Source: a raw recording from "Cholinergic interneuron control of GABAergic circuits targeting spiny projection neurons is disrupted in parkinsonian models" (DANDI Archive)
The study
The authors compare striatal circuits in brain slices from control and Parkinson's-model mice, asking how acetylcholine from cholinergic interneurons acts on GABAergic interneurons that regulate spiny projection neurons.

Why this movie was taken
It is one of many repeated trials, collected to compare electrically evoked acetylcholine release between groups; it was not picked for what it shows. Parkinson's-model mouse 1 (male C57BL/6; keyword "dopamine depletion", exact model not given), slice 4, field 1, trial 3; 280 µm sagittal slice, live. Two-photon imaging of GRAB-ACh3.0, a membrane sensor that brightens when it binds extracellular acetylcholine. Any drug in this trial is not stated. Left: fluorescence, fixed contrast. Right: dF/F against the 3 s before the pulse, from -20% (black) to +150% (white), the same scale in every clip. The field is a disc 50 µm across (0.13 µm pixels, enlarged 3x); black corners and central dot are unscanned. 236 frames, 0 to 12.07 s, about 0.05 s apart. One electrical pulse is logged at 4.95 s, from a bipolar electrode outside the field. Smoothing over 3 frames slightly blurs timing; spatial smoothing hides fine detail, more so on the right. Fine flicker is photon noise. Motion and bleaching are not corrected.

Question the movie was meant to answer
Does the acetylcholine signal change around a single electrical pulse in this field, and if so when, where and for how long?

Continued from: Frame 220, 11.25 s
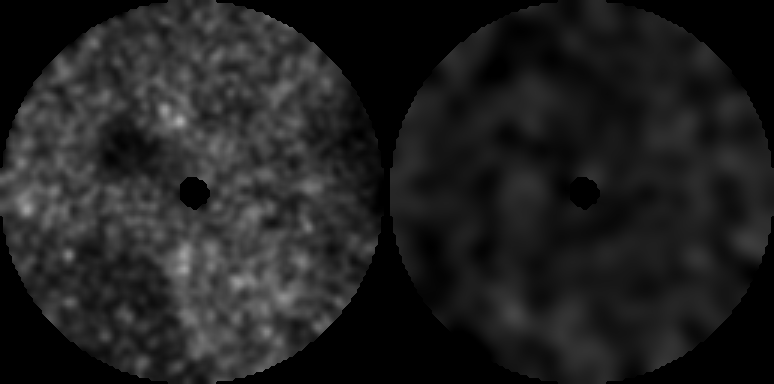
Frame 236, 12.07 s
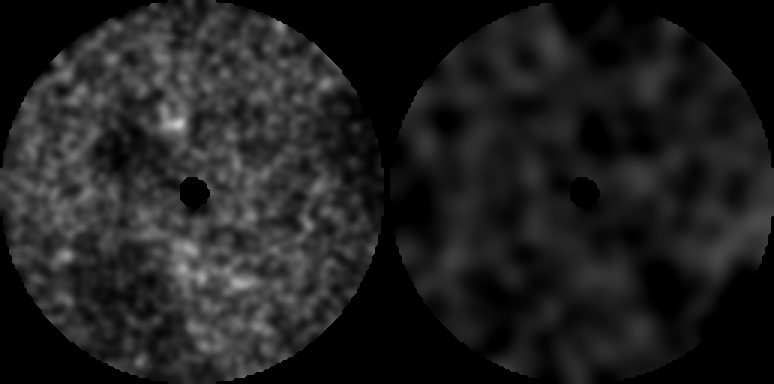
Acetylcholine over this neuropil stays near its pre-pulse level to the end, about 7.1 s after the shock, with no late release or rebound. GRAB-ACh3.0 sits about 4 to 5% under its reference, as the slow bleaching predicts. A patch near the lower right rim brightens at 12.07 s, about where fainter ones appeared at 11.25 and 11.51 s, but it is absent at 11.81 and 11.92 s. The final image is also grainier, probably because fewer raw frames are averaged at the end, so noise is likelier than release.

The cholinergic axons therefore gave one detectable response: a broad rise within about 0.1 s of the pulse, strongest in the upper tissue, half-decay by roughly 0.2 s after the pulse, and return to within a few per cent of baseline by about 0.75 s. Synchronous release followed by hydrolysis and diffusion explains this best, with sensor unbinding probably stretching the visible decay. Dopamine-depleted striatum here can still release acetylcholine; whether it releases more or less than control needs the other trials.

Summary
Cholinergic interneuron axons supply most striatal acetylcholine, and acetylcholinesterase clears it quickly. GRAB-ACh3.0 on cell membranes reports the balance of release and clearance. From 0 to 4.83 s this neuropil showed no release event, only a slow sag of about 1% per second that fits bleaching, so any ongoing firing was too scattered or weak to detect. Around the pulse at 4.95 s, acetylcholine rose across nearly all the sensor-bearing tissue. The rise was first visible at 4.88 s, because of frame averaging, and peaked at 4.98 to 5.03 s at about +75 to +80% dF/F on average, from about +60% in the lower outer tissue to about +97% in the upper. Many varicosities releasing together explain this better than diffusion from one source. The signal fell from 5.08 s with a time constant of about 0.17 s, reached half its peak at about 5.15 s, was a small tail by 5.44 s and was within a few per cent of baseline by 5.70 s. Acetylcholinesterase and diffusion probably removed the transmitter, with sensor unbinding stretching the visible decay; in other striatal slices a drug that inhibits the enzyme prolongs this sensor's single-pulse signal [PMC13449880]. The slice also shifted about 0.5 µm with the shock and crept back over about 1.5 s. That falsifies dF/F at the borders of sensor-poor patches but cannot produce the field-wide rise. No second shared release followed up to 12.07 s.

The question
Yes. Acetylcholine changes around the single pulse, and the movie answers whether, when and for how long clearly, to within the frame averaging. The level is flat through 4.83 s apart from bleaching, rises at 4.88 to 4.93 s, peaks by 5.03 s, decays through 5.44 s and is within a few per cent of baseline by 5.70 s, so the signal lasts about 0.5 to 0.75 s. Where is answered partly. The response is broad and strongest in the upper tissue; scan order explains the centre leading, sensor-poor patches cannot report well, and the tissue shift distorts their edges. One trial alone could hide a coincident spontaneous burst, but other fields stimulated at the same logged time begin to rise in the same image, so the pulse is the cause. The movie cannot show whether dopamine depletion altered release.

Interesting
1. Decay was broad and roughly proportional in the centre and outer tissue (5.08 to 5.24 s). This could mean clearance acts throughout the neuropil, with sensor unbinding setting part of the pace. Moderately confident. Test: partly inhibit acetylcholinesterase and measure sensor off-kinetics with brief acetylcholine puffs.

2. No field-wide dip or rebound stood out after 5.70 s; the late deficit of about 4 to 5% follows the bleaching trend. Cholinergic cells may lack a synchronous pause and rebound here, perhaps because dopamine is low, or the sensor may miss it. Low confidence. Test: record interneuron firing during imaging, compare controls, and use a muscarinic antagonist that blocks the sensor to reveal resting occupancy.

3. The upper outer tissue peaked at about +97% and the lower outer tissue at about +58%, although the lower tissue is no dimmer at rest, and a finer pattern partly repeated across independent frames. Release density may differ over tens of micrometres, but sensor responsiveness, background or depth could do this. Moderately confident in the difference, low confidence in its cause. Test: average trials, correct the tissue shift, normalise to saturating acetylcholine, and label cholinergic axons.

